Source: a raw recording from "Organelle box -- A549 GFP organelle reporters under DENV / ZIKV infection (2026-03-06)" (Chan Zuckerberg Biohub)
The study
Live A549 human lung adenocarcinoma cells, each well carrying one of six GFP-tagged organelle markers, were imaged in 3D every 6 h on a spinning-disk confocal in dengue-infected, Zika-infected and two uninfected wells. The collection allows organelle and cell appearance to be compared across conditions.

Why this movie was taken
It is one of nine ATG101 fields from the dengue well (C4); nobody chose it for what it shows. Left, grey: GFP-tagged ATG101, a marker for autophagosome formation sites, as a maximum projection that may not span the whole cell depth, shown at fixed contrast with gamma 0.7; the brightest parts can saturate. Right, grey: label-free phase, one plane, same field. Scale 0.353 µm per pixel. There are only 4 frames, at 0, 6, 12 and 18 h after the first; filming began a few hours after virus was added, exact time and dose not given. No channel reports which cells are infected. Cells can move, divide or detach unseen between frames. Bleaching, drift and focus are uncorrected. Fields of one well may overlap and are not independent replicates.

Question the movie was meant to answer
Do the ATG101 signal, cell shape or cell number change over 18 h in a dengue-exposed well, and does any change differ from uninfected wells?

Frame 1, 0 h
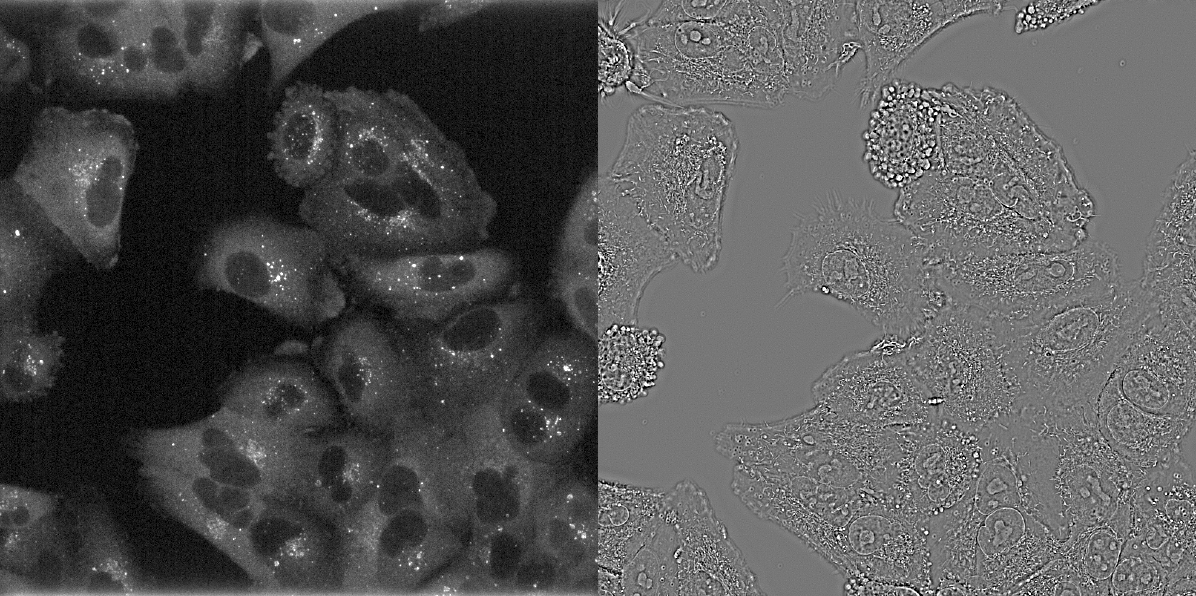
These A549 lung epithelial cells are attached and spread in a patchy sheet, with a cytosolic reserve of autophagy-initiation machinery and a smaller punctate pool. ATG101 belongs to the ULK1 complex with ATG13 and FIP200. In other cells, starvation or stress gathers this complex at ER-associated sites, where it starts autophagosome formation and then leaves; its partner ATG13 stays only about 3 min [PMC7138195]. Puncta therefore report initiation sites at one instant, not how much cargo is degraded, and 6 h sampling cannot follow individual sites.

Here ATG101 fills the cytoplasm diffusely and is largely excluded from the nuclei, several of which are lobed or share a cell. Puncta cluster beside the nucleus in most cells, some as fine swarms, others as a few large bright spots. The large ones might be clustered sites, aggregates or lysosomal autofluorescence.

Dengue replicates in invaginations of the ER, and elsewhere it has been found to engage autophagy and lipid-droplet breakdown [PMC3185800], so the experiment asks whether this pool shifts. A few hours after virus addition, most cells look intact, with clear nuclei and nucleoli in phase. Three cells, one only partly in view at the top, have heavily blebbed or vesiculated surfaces yet retain ATG101. Cells like these also occur in the uninfected wells, so they are no sign of infection by themselves. A fourth cell, in the upper left corner, is rounded on retraction fibres and might be in mitosis or poorly attached. This frame is an early reference, not an uninfected baseline.

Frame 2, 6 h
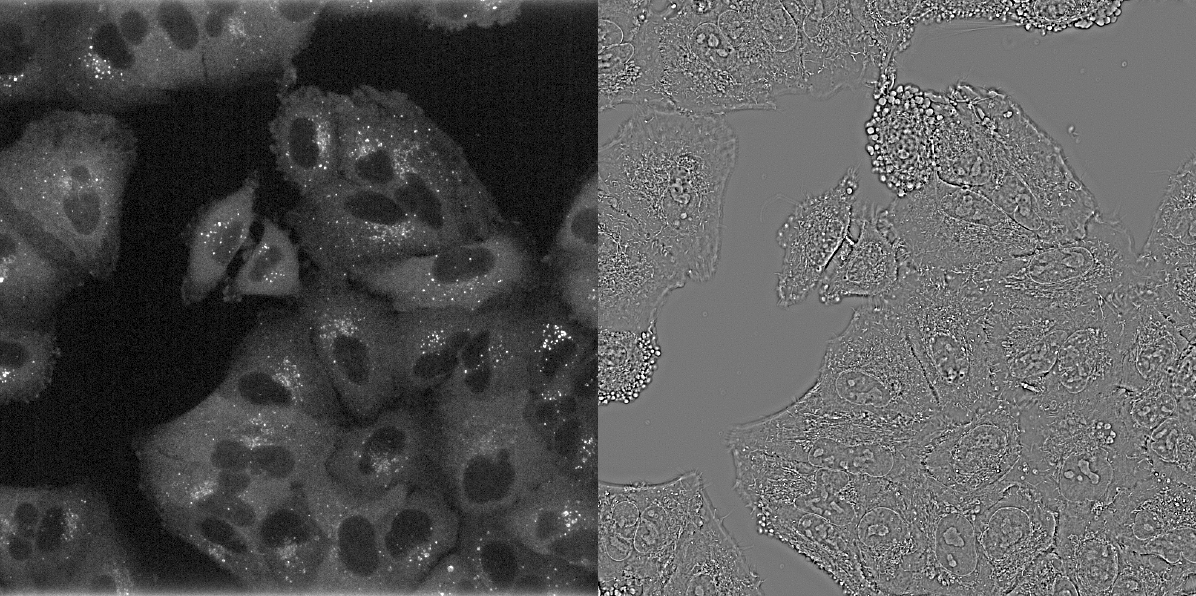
The culture is still growing and rearranging, with no field-wide shift in autophagy initiation. Where one spread cell sat at the sheet's free edge, two smaller neighbours now lie side by side, most likely daughters of a division missed between frames. Both carry ATG101 puncta, so each has initiation sites or inherited bright bodies. Their diffuse ATG101 is about as strong as in the single cell before, so the protein did not rise; the less distinct nuclei probably reflect a compact, thicker body rather than nuclear import. Nearby, edge cells have spread and closed a notch in the sheet, and cells now cover about 79% of the field, up from 75%.

In the upper left corner, where a rounded cell stood, a flat cell with paired or lobed nuclei and puncta now lies, so that rounding was probably not death.

Elsewhere, ATG101 remains cytosolic with puncta mostly beside nuclei. Patterns differ between cells, but these sites turn over far faster than 6 h, so such differences do not establish a trend.

The vesiculated cells, including the one partly in view at the top, remain attached and retain ATG101, which weakens the idea that they were about to die. Obvious widespread damage is absent, but that says little about infection: elsewhere, fully dengue-infected A549 cultures still looked like uninfected ones at 28 h [PMC3966871].

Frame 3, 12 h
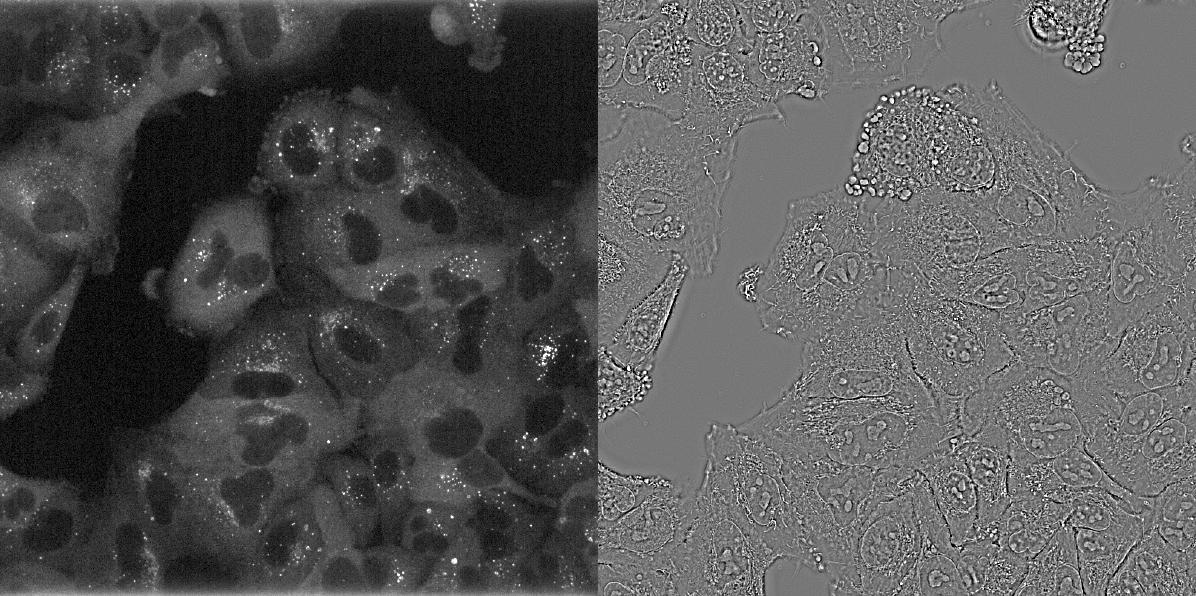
The sheet keeps closing over its gaps, now covering about 84% of the field, while autophagy initiation shows no field-wide shift. Edge cells have spread into the lower-left gap, and the narrow gap between the upper and left groups has closed, so most cells remain motile and adherent.

At the free edge, the two small cells have given way to one broad cell body with two nuclei and no resolvable boundary in ATG101 or phase. Incomplete cytokinesis that later regressed, cell fusion or tight overlap could explain this, so my earlier account of two separate daughters is less secure. Lower in the sheet, two compact cells with small nuclei now lie side by side where cells were flat; they are probably new daughters, and both carry puncta.

One large perinuclear ATG101 cluster at the right persists beside its nucleus. Individual initiation sites last minutes, so it is probably a long-lived body, or a region where sites keep forming.

Surface vesiculation stays local: it now also surrounds a neighbour of the first vesiculated cell, which has become more compact. At the top, where a vesiculated cell was spread, two forms now adjoin. One is a smooth rounded body on retraction fibres, bright with diffuse ATG101 and without a visible nucleus or puncta; it might be a mitotic cell or one losing its grip. The other is a retracted lobe with large blebs that still holds puncta. Neither is shown to be dying, and neither can be assigned to dengue.

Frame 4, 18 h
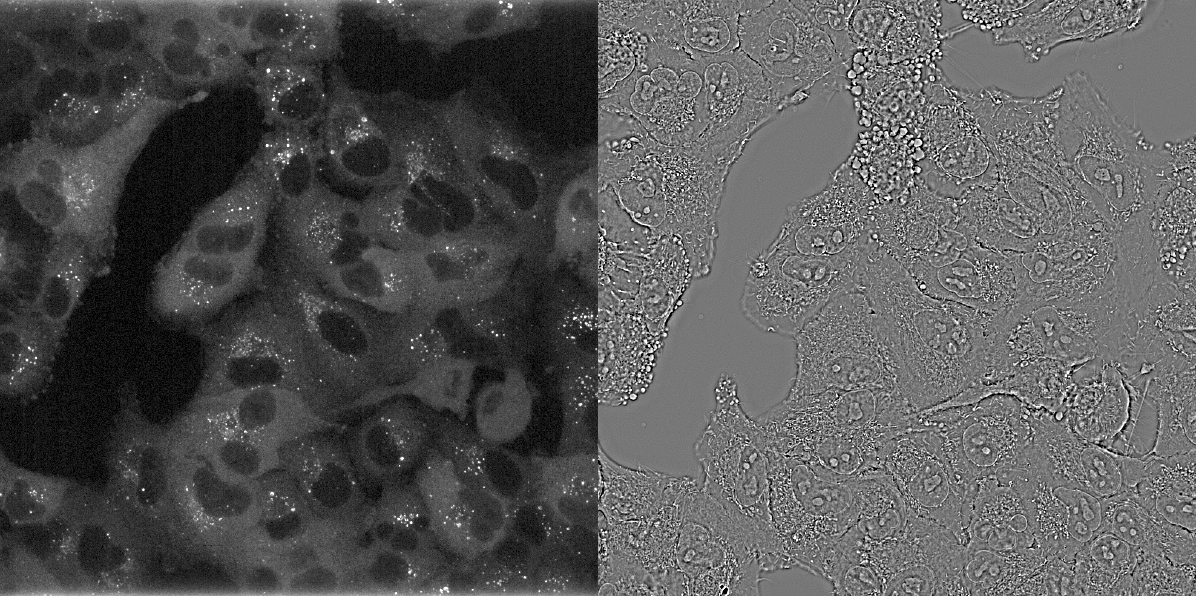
The sheet keeps closing its gaps, now covering about 89% of the field, with no clear field-wide rise or loss of ATG101 puncta. Cells have spread into the upper-right gap, and the vesiculated region beside the free edge now meets the upper group. The neighbour that vesicles surrounded at 12 h appears to be clear of them, with an intact nucleus and puncta. Vesiculation can therefore probably recede without killing a cell, unless cells have changed places.

Lower right, a flat cell with one large nucleus has been replaced by two compact cells. Their nuclei are small and poorly cleared of signal, their ATG101 is diffuse with no distinct puncta, and a gap crossed by retraction fibres has opened beside them. They are probably recent daughters. Elsewhere autophagy initiation is repressed in mitosis and restored after division, probably through CDK1 [PMC7138195], although another study found that CDK1 promotes mitotic autophagy [PMC7282624]. Mitosis need not be the reason, because the flat cell before them already lacked bright puncta at 12 h. Retraction under stress is the alternative.

The edge cell keeps two nuclei in one body, favouring binucleation over separate daughters. A dense cluster like the one at the right now sits about 16 µm away, beside a nucleus at the field's edge, so the cell and its cluster have probably moved together. At the top, spread cells with a clear nucleus and puncta occupy the place of the rounded one, which fits respreading or division better than death.

Uninfected wells show the same gap closure and vesiculated cells, so nothing here can be assigned to dengue.

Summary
These A549 cells keep ATG101, a ULK1-complex subunit, mainly as a diffuse cytosolic reserve, with a smaller punctate pool usually beside the nucleus. In other cells, the complex gathers briefly at ER-associated sites to start autophagosomes; ATG13, its partner, stays about 3 min [PMC7138195]. Six-hour sampling therefore shows successive snapshots of initiation, not the fate of individual sites or the rate of degradation.

Both pools were present from 0 to 18 h, with marked differences between cells but no clear field-wide shift. Meanwhile the patchy sheet rearranged and closed gaps. At the free edge, one spread cell was replaced by two small bodies at 6 h, then by one apparently binucleate body at 12 and 18 h. A bright perinuclear cluster stood at the right at 6 and 12 h, and a similar one, probably the same, lay about 16 µm away at 18 h. Surface vesiculation was present from the start on three cells and stayed local, while most cells remained attached. Compact pairs, probably new daughters, appeared lower in the sheet at 12 h with puncta, and at lower right at 18 h without them.

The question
This field shows no obvious ATG101 response. Bright puncta stay at about 8 per 1000 µm² of cell area (7.9, 7.5, 8.8, 8.4), and diffuse ATG101 falls by roughly 9%, without correction for bleaching or focus. Cells spread from about 75 to 89% of the field, and nuclei look more crowded by 18 h, suggesting a modest rise in cell number, but division and migration are not separated.

Three uninfected fields behave much the same: puncta start at 6.3–7.7 and end at 6.5–7.8 per 1000 µm², diffuse signal changes by −8 to +9%, and cover rises from 61–69% to 83–92%. They also contain vesiculated cells that stay attached. No change here is therefore distinct from uninfected wells. Two other fields of the dengue well did rise, from 8.5 to 11.9 and 9.5 to 11.3, which leaves a small dengue effect possible. It is not established: there is one dengue well, fields may overlap, and infected cells are unmarked. Lack of damage does not exclude infection, since fully infected A549 cells elsewhere looked normal at 28 h [PMC3966871].

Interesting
1. Vesiculated cells appear to survive, and may recover. The cell near the upper free edge remains attached from 0 to 12 h, and a neighbour with vesicles around it at 12 h looks clear of them at 18 h. ATG101 follows the scalloped margin, favouring cytosol-filled blebs over attached debris. Similar cells in uninfected wells make dengue an unnecessary cause. Persistence is fairly certain, recovery less so, because identities cross 6 h gaps. Test with minute-scale imaging, membrane and annexin V dyes, then viral antigen staining.

2. Two bodies become one binucleate body (6–18 h). Regressed cytokinesis could explain this, as could fusion or overlap; paired and lobed nuclei elsewhere, including in uninfected wells, suggest division errors may be common in this line. Moderate confidence in binucleation, low in mechanism. Test with minute-scale imaging of nuclear and membrane markers.

3. The compact cells at 18 h have diffuse ATG101 and no distinct puncta. They may be new daughters with initiation still low after mitosis, or stressed, retracted cells. But the flat cell before them already lacked bright puncta at 6 and 12 h, while the likely daughters at 6 and 12 h carried them, so a low-puncta lineage is as likely. Low confidence: one pair, one time point. Test by imaging ATG101 with FIP200, LC3 and a cell-cycle reporter through division.

